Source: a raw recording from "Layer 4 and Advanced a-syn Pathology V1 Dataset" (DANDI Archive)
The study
Alpha-synuclein preformed fibrils (PFFs), which seed Lewy-like aggregates, were injected into mouse primary visual cortex (V1), and neuronal calcium was imaged there in vivo months later. This file does not say whether the mouse got fibrils or was a control.

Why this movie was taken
It is one of many recordings made to follow layer 4 activity 3-6 months after injection, and was not chosen for what it shows. Live Scnn1a-Cre:GCaMP8s mouse 1388, 4 months after injection, run DG01 (DG read as drifting gratings; stimulus times not stored). Two-photon imaging of GCaMP8s, mainly in layer 4 excitatory neurons; it brightens when they fire and does not label aggregates. Left: fluorescence, fixed contrast, gamma 0.8. Right: same field, dF/F against each pixel's 30th percentile in the clip, 0% (black) to +86% (white); fine speckle is noise, embossed edges are tissue motion. Excerpt of raw frames 119-718 of 1500 at 10 Hz, 4 averaged per frame: 150 frames, 0.4 s apart, 0-59.6 s on the clip's clock. Brief events are blurred. Frames rigidly aligned, resized and smoothed. Scale not recorded; the picture may be rotated or mirrored.

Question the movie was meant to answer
Which cells in this field change in calcium signal during the visual stimulation run, when, and how are they distributed?

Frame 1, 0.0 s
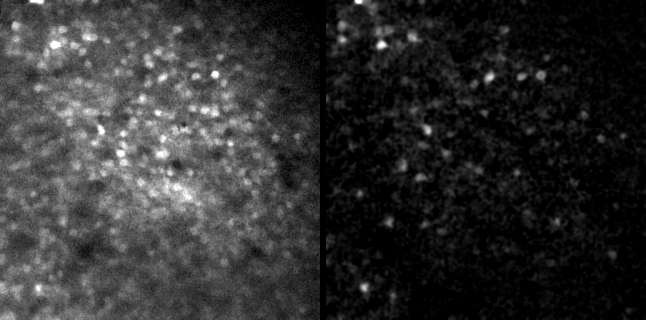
These are mostly layer 4 excitatory neurons of mouse V1, the main cortical targets of visual thalamic input. In V1 generally, thalamic drive and dense recurrent excitation make such cells fire, inhibition keeps the firing sparse, and many cells respond best to particular grating orientations or directions. Spikes open voltage-gated calcium channels, and the calcium that enters binds GCaMP8s, so a soma brightens quickly and dims over the following few hundred milliseconds or more as calcium is pumped out. The run probes which cells respond to what are probably drifting gratings, in cortex where seeded alpha-synuclein could disturb synapses or excitability; whether this mouse received fibrils is unknown.

At this moment the network is sparsely active. Dozens of labelled somata are resolved in the fluorescence image, packed most densely in the central and upper part, over a haze probably from neuropil and out-of-focus cells. Only a couple of dozen or fewer stand clearly above their own baseline in dF/F, the strongest in a loose upper group, with others scattered singly among quiet neighbours. Several bright somata show little dF/F, so their brightness probably reflects high indicator content or steady calcium rather than a current transient. Small dark gaps are probably vessels or unlabelled cells. Without stimulus times, this activity could be evoked or spontaneous.

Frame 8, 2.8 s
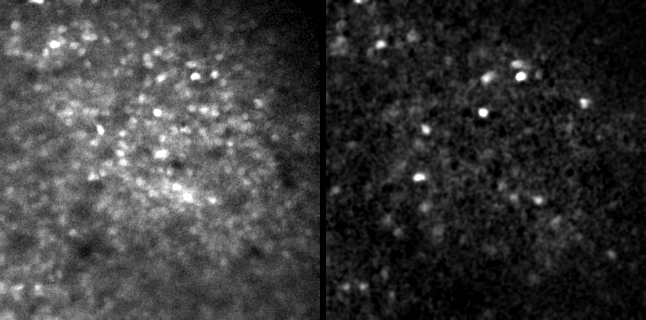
The active set is turning over: layer 4 cells start firing in small, staggered groups rather than the whole field igniting together. A central soma climbs from near baseline, is strong by 1.2 s and stays bright to 2.8 s; GCaMP8s would have dimmed appreciably after one brief burst, so this cell is probably spiking repeatedly. The soma at the left edge of the dense region dims, flares again by 1.6 s, then declines. From 2.0 s a cell in the upper group and a lower-left soma brighten together despite their distance, so some onsets may share drive, and weaker cells join on the lower right.

On the right, one cell peaks near 0.8 s and is fading by 2.0 s, as a close neighbour brightens toward 2.8 s. Nearby cells thus need not share timing, as expected in mouse V1, where preferences are intermixed. Much of the far upper-left group wanes, though its strongest member stays bright. The faint rise between somata from 1.2 s may be neuropil activity. A stimulus change or spontaneous activity could explain this staggered shift.

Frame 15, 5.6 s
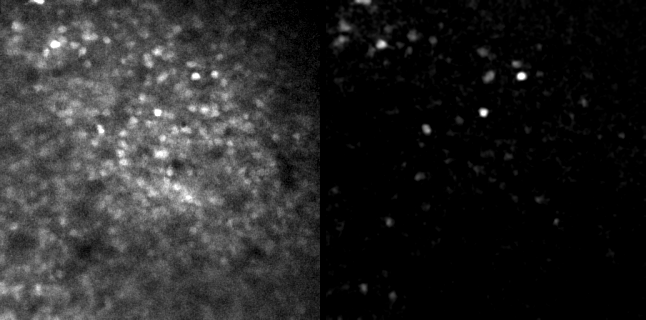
Individual layer 4 cells are now going through their own rounds of firing and recovery. The central soma dims gradually to a low near 4.4-4.8 s, then brightens again by 5.2 s and holds, so it has probably fired a new burst. The cell at the left edge of the dense region fades by 4.0 s, flares at 4.8-5.2 s and is declining by 5.6 s. The two rebounds fall within about half a second of each other, so a shared input could have started both, although only the central soma keeps its signal. The strongest upper cell stays bright throughout, suggesting sustained spiking, while the lower-left soma decays over about 2 s without recovering, as calcium is cleared. A far-right cell gives only a brief transient near 3.6 s.

Between 5.2 and 5.6 s the haze between somata drops by about a tenth almost everywhere at once. Cell outlines stay sharp and the haze loses proportionally more than the somata, which favours a synchronised fall in neuropil activity over a focus shift; in mouse V1, neuropil signals are visually driven and coherent over at least 200 µm [PMC5519560]. The lost background may still exaggerate the dimming of weak cells.

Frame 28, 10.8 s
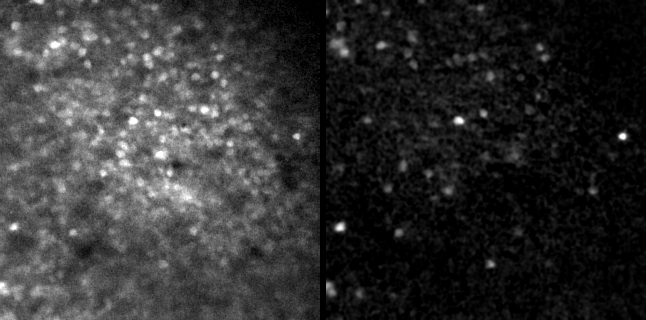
Layer 4 activity is being handed from one set of cells to another, over seconds rather than in one step. The strongest upper cell and the central soma, long sustained, decline after about 6.4 and 7.2 s respectively. The upper cell is nearly at baseline by 9.2 s while the central soma keeps a weak signal, so their spiking has probably slowed or stopped as calcium is cleared. Several far upper-left cells, weak at 6.8 s, brighten again together to about 8.4-9.2 s. A close neighbour of the central soma, quiet at 8.0 s, is strong by 9.2 s and stays so, again showing that adjacent cells need not share timing.

At the left margin, a cell begins rising by 6.4 s and remains bright, implying continued firing. A far-right cell stays weakly active from 6.4 s, then jumps between 10.0 and 10.8 s. These staggered onsets could reflect different stimulus preferences or spontaneous activity.

The haze returns by 7.2 s with no change in the sharpness of the cells, so its earlier drop was reversible and more likely fluctuating neuropil activity than a change of focus.

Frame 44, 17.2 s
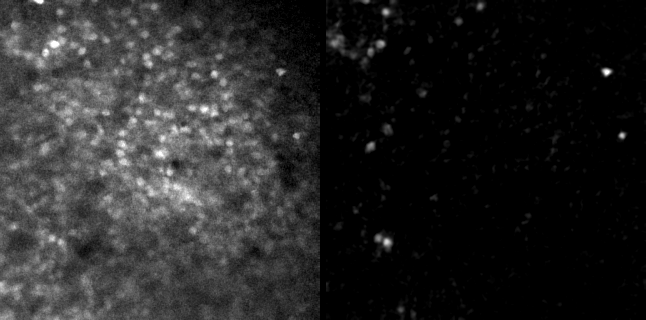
Layer 4 activity passes to another set of cells, and this time several widely spaced cells start within about a second. The strong central cell weakens unevenly from 10.8 s and has almost reached baseline by 16.0 s. The left-margin cell holds until about 12.8 s, then decays over a few seconds, so both have probably stopped their sustained firing. As they fade, a top-edge cell climbs from 12.8 s to a strong peak at 13.6-14.4 s. A second upper cell, a left-hand soma, one member of a tight lower-left pair and an upper far-right cell all begin rising at 13.2-14.0 s. The left-hand soma's neighbour and the other member of the pair join more weakly, and the upper far-right cell becomes very strong by 16.0-16.4 s.

This clustering fits a change of stimulus recruiting differently tuned cells, but a spontaneous shift in network state could do the same. A rise in the haze at 12.4-12.8 s, just before these onsets, may be a neuropil response to such shared input. The other far-right cell fires across the transition and has clearly dimmed by 17.2 s, so the switch is incomplete.

The haze drops sharply again at 17.2 s while the strongest cells stay bright, so weak cells may be hidden in that last frame.

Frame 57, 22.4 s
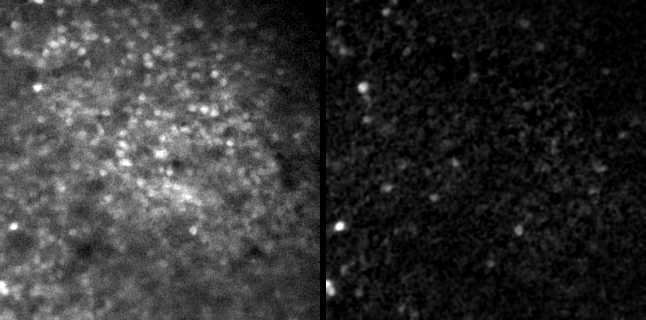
Layer 4 activity is passed on again, with one set of cells shutting down before and while another starts. The lower-left pair and the upper far-right cell fade from 17.2 s and keep fading after the haze recovers at 19.2 s, so their decline probably reflects reduced spiking and calcium clearance rather than lost background. Around 18.0-18.8 s the whole field nearly blacks out. The haze sinks by about 15% in dim and bright areas alike over roughly 1.5 s, then recovers within 0.4 s, while cell outlines stay sharp. A slow fall and quick recovery suit a quiet network or neuropil state ended by renewed input better than a focus shift, although the cause is not recorded.

From 19.2 s the left-margin soma that fired earlier and another cell at the lower-left edge brighten together and remain active to 22.4 s, implying continued firing. A further cell higher on the left side, faint at 21.6 s, is strong at 22.4 s, when a lower central soma also rises. The shared onset of the first two, as the lull ends, suggests common input, perhaps a new grating or a spontaneous event; the later recruits show that timing still differs between cells.

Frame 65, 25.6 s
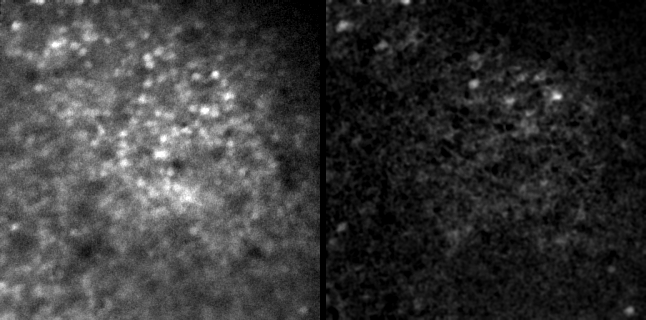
Layer 4 activity is being handed over again, from cells along the left side and centre to an upper group. The soma higher on the left that had just switched on fades sharply by 23.6 s. A central soma flares near 22.8 s and a lower central one builds to about 23.2 s; both have faded by 24.4 s. The lower-left-edge cell is nearly gone by 24.0-24.4 s, while the left-margin soma dims more slowly to a faint signal at 25.6 s. Their spiking has probably slowed or stopped at different times.

Two neighbouring upper cells begin rising near 23.6 s and are clear by 24.0-24.4 s, as are cells near the far upper-left and lower-right corners. Their similar timing over wide distances suggests shared input or a network-state change. Another upper soma brightens abruptly at 25.6 s.

The tissue moves during this switch: cells soften from 24.0 s and embossed edges appear at 24.4-25.2 s, perhaps because the mouse moved. The first changes precede the blur, so the handover is probably not just an artefact, but most of it coincides with the movement. A change in behavioural state is therefore one candidate for the shared drive, and weak changes here are uncertain.

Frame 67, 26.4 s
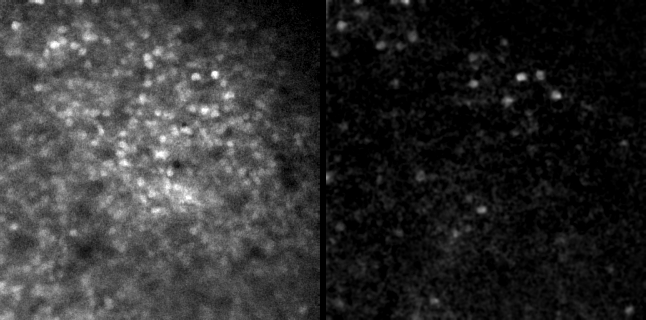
The upper layer 4 group is still recruiting cells, so the handover has become a local cluster of co-active neurons. A further upper soma brightens clearly by 26.0 s and holds to 26.4 s, with a weaker rise in its neighbour by 26.4 s. They join the soma that lit up at 25.6 s, which stays strong but dims slightly, and two weaker upper cells that persist. The clear onsets fall within about a second, which suggests shared drive, from a grating they all prefer or from recurrent excitation among them. A lower central soma, far from this group, also brightens at 26.0 s and stays active, so the recruitment is not purely local.

Tissue motion still distorts cell outlines at 26.0 s and may blur exact onset times. By 26.4 s the active somata are compact and round and remain bright as the haze falls, which supports real calcium rises. The haze drop could reflect quieter neuropil or the tissue settling back into focus, so several faint cells now visible in the far upper-left may have been partly hidden before.

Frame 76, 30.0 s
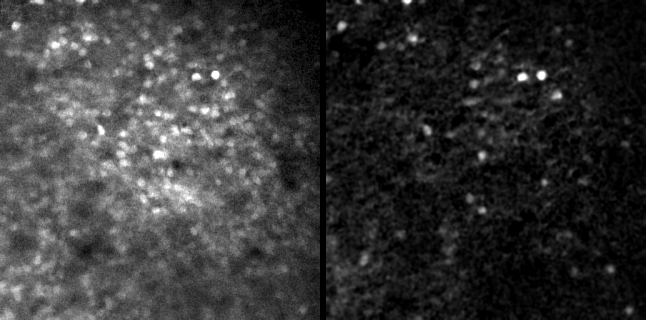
The upper layer 4 group is narrowing to a few persistently active cells while others join elsewhere. The two adjacent upper somata dip at 27.2 s and then flare separately: one jumps by 27.6 s, while its neighbour builds later and is strongest at 30.0 s. They have probably fired fresh bursts with different timing, so any shared drive does not lock them together. A third upper cell persists, but another fades by about 28 s.

The lower central soma strengthens to a peak near 28.0 s, then decays over more than a second, consistent with slowing spikes and calcium clearance. A central soma and a left-hand one are clear by 29.6 s and still bright at 30.0 s, with a weaker cell to their right. A new stimulus or spontaneous activity could explain this scattered recruitment.

The haze rises at 27.6-28.0 s with faint lower cells, then falls, perhaps from brief neuropil activity. Streaked edges around the upper group at 29.6-30.0 s suggest tissue motion, making weak signals there uncertain.

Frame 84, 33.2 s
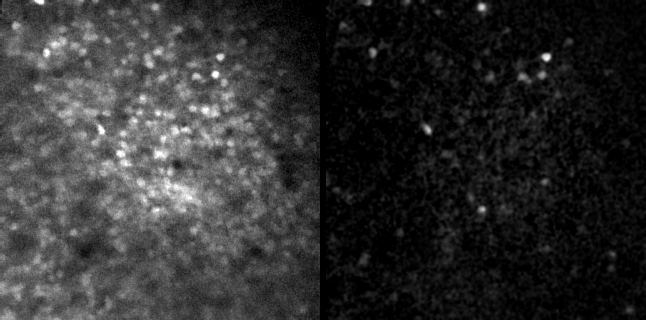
The upper layer 4 group is changing hands within itself: its two long-active neighbours wind down as a previously quiet cell beside them takes over. The pair stays strong through 31.2 s, then dims over one to two seconds to a weaker signal, so their spiking has probably slowed as calcium is cleared. The adjacent soma, barely visible at 31.6 s, is bright by 32.0 s and remains so, an abrupt onset followed by probable continued firing. Differently tuned neighbours responding to a new stimulus, or local competition through inhibition, could produce this; the frames cannot separate them.

Elsewhere timing differs again. A far upper-left cell flares at 30.4-31.2 s and has gone by 32.4 s. The lower central soma rebuilds to a strong signal that holds from about 30.4 to 32.0 s, then decays, while the central soma is lost by 32.8 s. The left-hand soma, at the edge of the dense region, dips near 31.2 s and recovers, probably with renewed spiking. Two upper cells, one near the top edge, join by 32.8 s. The streaks have gone by 31.2 s, but the tissue blurs again briefly at 32.4 s. The takeover at 32.0 s came before that blur, and the new cells are still bright once the field is sharp at 32.8-33.2 s, so motion does not explain them.

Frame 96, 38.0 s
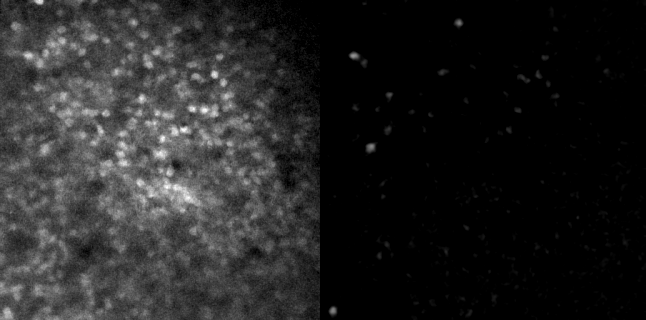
A widely scattered set of layer 4 cells fires together for a few seconds, then the field goes quiet. An upper-central soma flares by 34.0 s. By 34.8 s its neighbour, three cells across the upper left and one at the lower-left corner are strong, while a left-hand soma is rising toward its peak near 36 s. The left-hand soma, the far upper-left cell and an upper cell near the top edge were also active together around 14-17 s, so part of this set is returning. Recruitment this clustered over such distances suggests shared input, such as a grating preferred by intermixed cells, although a spontaneous event is possible. Meanwhile the cells bright at 33.2 s wane, the lower central one soonest.

The new cells do not stop together. The upper-central pair weakens by 35.6 s and one upper-left cell by 36.4 s, so spiking probably slowed there before the haze collapsed at 37.2-38.0 s. That near-uniform fall leaves cell outlines sharp, so quieter neuropil is likelier than a focus shift, and it exaggerates the final dimming. The far upper-left, left-hand and corner cells still stand out. The top-edge cell also remains visible but weakens with the rest.

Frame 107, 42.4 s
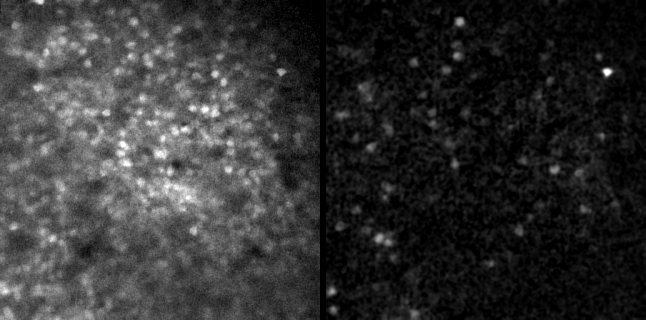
Layer 4 activity restarts in a few separate cells as the haze recovers, and the strongest signal then passes from a lower-left pair to an upper far-right cell. One member of the pair goes from near baseline at 38.0 s to very bright by 38.8 s with its neighbour weaker, an abrupt onset that implies a strong burst. It stays high to about 40.0 s, then dims over two seconds, as spiking probably slows and calcium is cleared. The upper far-right cell ramps from weak at 38.8 s to strong by 41.6 s, consistent with accumulating spikes, and a close neighbour just above it is active from about 38.8 to 41.6 s.

This pair and the upper far-right cell are the same cells that fired together at 14-17 s, although then the other member of the pair was the stronger. Their return as a group suggests shared tuning or strong functional links, without saying which. The far-right and top-edge cells both flare as the haze falls near 41.2-41.6 s, so background cannot explain their rise.

The far upper-left cell fades by 41.6 s and the left-hand soma weakens by 42.4 s, when scattered right-central and upper cells appear. New visual drive or spontaneous activity remains possible.

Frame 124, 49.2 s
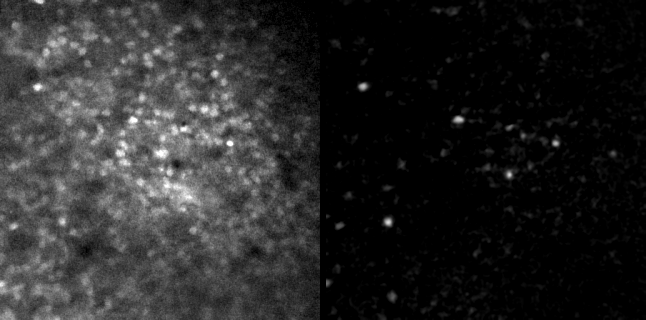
Layer 4 activity moves from the far-right cell to a staggered set of mostly left-side cells, several of which fire for seconds. The far-right soma fades from about 42.8 s to a weak signal by 45.6 s and near baseline by 46.8 s, a slow decline suggesting that spiking tapers as calcium is cleared. Meanwhile an upper-left soma is strong by 43.6 s, peaks near 47 s and is still lit at 49.2 s, so it has probably spiked repeatedly. A left-margin cell builds alongside it, peaking near 46.8 s, but is weak by 49.2 s; similar drive need not end together. These two, with a lower-left-edge cell and a central soma active here, also fired in the 19-24 s set, so this looks like a partial return of that group. An upper-central cell peaks earlier, near 45.6 s.

A second wave follows. A right-central cell and a lower-left one are strongest at 48.0 s, the latter rising from faint at 46.8 s right beside the earlier pair, which had faded, again showing that close neighbours keep separate timing. Two central cells stand out at 49.2 s even as the haze collapses, which supports real firing but may hide weaker cells. A changing stimulus or spontaneous activity could explain this sequence.

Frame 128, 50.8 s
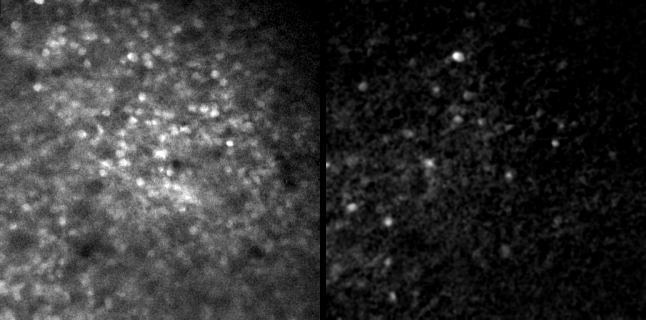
Layer 4 falls into a near-silent state and then switches on a different set of cells within about half a second. From 49.2 to 50.0 s, almost only the cells already active remain visible, and most of them dim, so little new spiking is apparent. Whether the whole network is quiet is uncertain, because the low haze could also hide weak cells.

An upper soma breaks the lull: it appears at 50.4 s, while the haze is still low, and is the strongest cell by 50.8 s, which implies a real burst. At 50.8 s a left-central soma and a left-hand one beside the persistent lower-left cell join abruptly, along with weaker cells. The haze returns more over the left and centre than the far right, favouring synchronised neuropil input to those regions, though a tilted focus shift could look similar. The upper-left and central cells bright at 49.2 s stay weak despite this rise, so their spiking has probably slowed. A new grating or a spontaneous up-shift fits.

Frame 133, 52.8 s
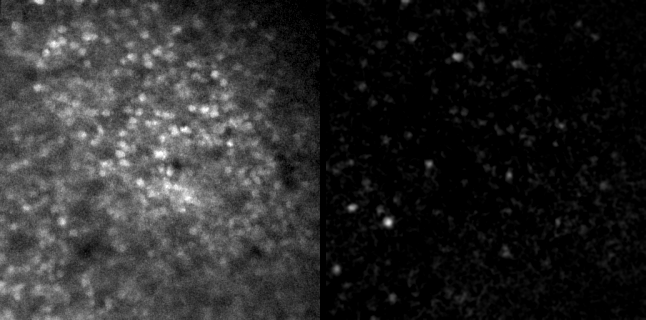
The newly recruited layer 4 set proves short-lived: most of its cells give one burst and decline, while the persistent lower-left cell fires afresh. The left-hand soma peaks at 51.2 s, the left-central one at 51.2-51.6 s, and the upper soma stays strong until about 51.6 s. All three then dim, the left-central cell to a faint signal by 52.8 s and the other two to weak ones, as spiking probably slows and calcium is cleared. Their similar rise and fall fits shared transient drive, perhaps a grating onset, or a brief spontaneous up-state.

The lower-left cell instead climbs to its strongest at 52.0-52.4 s and is still bright at 52.8 s, implying renewed spiking. A weak cell right beside it appears at 51.6 s without matching its strength. Another cell at the lower-left margin emerges from 52.0 s and stands out even as the haze falls, supporting a real onset. That haze drop may exaggerate the fading of weaker cells elsewhere.

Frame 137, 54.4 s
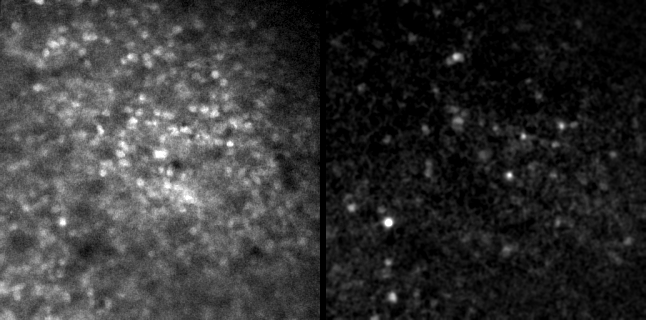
Layer 4 activity builds gradually rather than switching on abruptly: the persistent lower-left cell intensifies while a loose right-central set is slowly recruited. The lower-left cell is stronger at 53.6 s than at 52.8 s and stays very bright to 54.4 s. Lit for several seconds, it is probably still spiking repeatedly. A cell below it rises to a peak near 53.6-54.0 s, then weakens slightly, while the lower-left-margin cell that emerged at 52.0 s fades by 53.6 s, so its firing was brief.

A right-central soma climbs from weak to strong by 54.4 s, and two cells above it, faint at 53.6 s, also become clear. Such ramps suggest accumulating calcium from continued spikes. An upper soma re-brightens at 54.4 s, probably with a fresh burst. The haze partly returns from 53.2 s, but these compact rises exceed it, so background alone does not explain them. Shared visual drive or a spontaneous shift in network state could recruit this scattered set.

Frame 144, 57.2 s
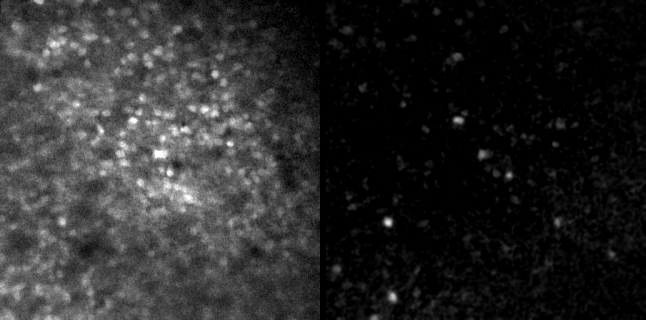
The layer 4 set that had been building now winds down cell by cell, while a few central cells join late. The upper soma peaks near 54.8 s and then dims. The right-central soma weakens after 55.2 s, and a cell above it is active only at about 54.8-55.2 s. The persistent lower-left cell fades slowly from 55.2 s but is still among the strongest at 57.2 s, so its spiking is probably tapering as calcium is cleared. The cell below it, near the bottom edge, holds on.

An upper-central soma flares at 55.2 s, then settles to a lower, sustained signal, suggesting a burst followed by continued firing. A central soma, faint at 56.0 s, rises by 56.8-57.2 s even as the haze falls, supporting real recruitment. Two right-hand cells appear weakly from 56.0 s.

By 57.2 s the haze is lost most over the left and centre and persists at the lower right, the regions that gained most at 50.8 s. Regionally shared neuropil activity or tilting focus could explain both, and weak cells may be hidden.

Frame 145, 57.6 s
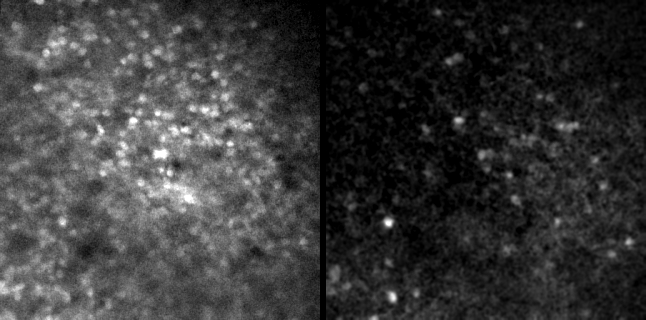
Layer 4 activity spreads to the right side of the field within 0.4 s, while the left side gains little. A cell at the far-right edge, not distinguishable at 57.2 s, is now clear beside a weakly active neighbour, and two more cells appear above them. A short row of upper-right somata strengthens and a lower central cell emerges from near baseline. Onsets this close together suggest shared input, perhaps from a grating or a spontaneous up-shift.

The haze also returns, mainly over the right and lower field, whereas at 50.8 s it favoured the left and centre. Neuropil drive may therefore shift between regions, though variable focus tilt could look similar. The new somata exceed this haze, but the weaker ones may only have been unmasked.

The central soma that rose by 57.2 s is about as bright as before, gaining little beyond the added background, so it has neither fired a strong new burst nor stopped. The persistent lower-left cell and the one near the bottom edge remain bright, consistent with continued spiking.

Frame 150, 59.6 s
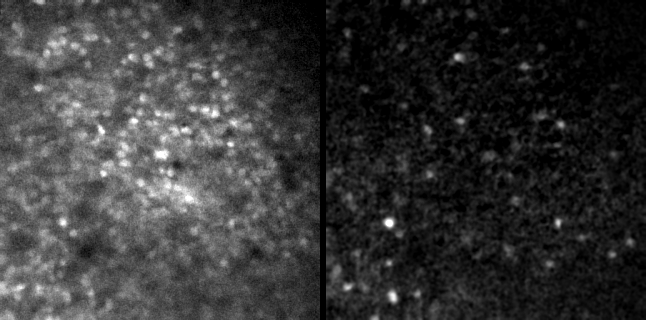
The right-sided layer 4 recruitment proves brief, and activity settles into a few scattered cells with separate timing. The far-right-edge soma and one above it peak at 58.0 s, then decline, the latter to near baseline by 59.2 s, as spiking probably slows and calcium is cleared. Part of the upper-right row also fades. These declines coincide with a haze drop at 58.4 s, which may exaggerate them.

Against that drop, one member of an upper pair brightens sharply at 58.4 s, peaks near 58.8 s and then dims slightly, suggesting a fresh burst. A lower right-central cell, weak until 58.4 s, is strong from 58.8 s to the end, so it has probably kept firing. A lower-left-margin cell joins at 59.2 s, and the persistent lower-left cell stays brightest. Streaked texture at 59.2-59.6 s suggests slight motion, making weak changes uncertain.

The clip ends with sparse, intermixed activity still turning over; without stimulus times, visual tuning and spontaneous activity cannot be separated.

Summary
Layer 4 excitatory neurons fire when thalamic and recurrent excitation outweigh inhibition. Spikes admit calcium, which brightens GCaMP8s until it is cleared. Throughout this minute the network stayed sparsely active, with the active set changing over seconds. At 0-10 s an upper group and central cells dominated. Firing then passed to a top-edge cell, left-hand and lower-left cells and an upper far-right cell, most starting at 12.8-14.0 s, and then to left-margin cells (19.2-22.4 s). An upper cluster followed (23.6-33.2 s), its start coinciding with tissue motion, and a quiet neighbour joined it at 32.0 s as two members waned. A scattered set fired near 34-36 s, then a lower-left pair (38.8 s), a far-right cell (41.6 s) and left-side cells (43.6-49.2 s). After a lull, new cells fired brief bursts at 50.4-51.6 s. One lower-left cell stayed active from about 48 s to the end, while right-sided recruitment at 57.6 s was brief. Three field-wide lulls, deepest at 18.4, 38.0 and 50.0 s, lowered the haze by 11-16% while cells stayed sharp, so they are more likely quieter neuropil than lost focus.

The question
Partly answered. The movie shows which cells changed and approximately when. About 80 somata, scattered across the field, rose at least 40% above their surroundings at some moment, but only about four did so at any one time (range 1-11). Strong events typically lasted 2-4 s at half height. Activity was intermixed rather than moving as one front, with temporary clusters such as the upper group at 26-33 s. Some groups partly returned: cells active at 14-17 s fired again at 34-42 s, and cells of 19-24 s again at 42-49 s. Clustered onsets near 13.5, 34, 50.8 and 57.6 s could be stimulus-linked, but without stimulus times the movie cannot separate visual responses from spontaneous activity. It also cannot show tuning or any fibril effect. Motion at 24-26 and 32.4 s and haze changes make weak events uncertain.

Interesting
First, the lower-left pair, the upper far-right cell, a left-hand soma, a far upper-left cell and an upper cell near the top edge recur as a group. Across the clip, returns of similar sets exceed time-shifted traces (p about 0.01), although the individual windows were chosen by eye. They could share tuning to a repeated grating or form a recurrent ensemble; in layer 2/3 of mouse visual cortex, ensembles found in spontaneous activity also appear in evoked activity [PMC8376248]. Test by comparing coactivity across the full run with grating times and darkness.

Second, the haze may carry a stimulus rhythm. In four other grating runs of this dataset it rises and falls every 4.0 s, but not in a spontaneous run. In this clip that rhythm is weak (p about 0.05), yet the lulls at 18.4, 38.0 and 50.0 s fall at nearly the same point of a 4-s cycle. Grating-driven neuropil is a plausible cause, since V1 neuropil responds reliably to gratings [PMC5519560]; confidence is moderate for the other runs and low here. Test with stimulus times and a calcium-insensitive reference fluorophore.

Third, several somata, including a bright central one, are bright in fluorescence but show little dF/F in many frames. They could be silent, untuned, rich in indicator or chronically high in calcium; near-continuous activity would also raise the percentile baseline. Confidence in any cause is low. Test with more stimuli, lifetime imaging of a suitable calcium sensor, and post-mortem phospho-synuclein staining matched to these cells.

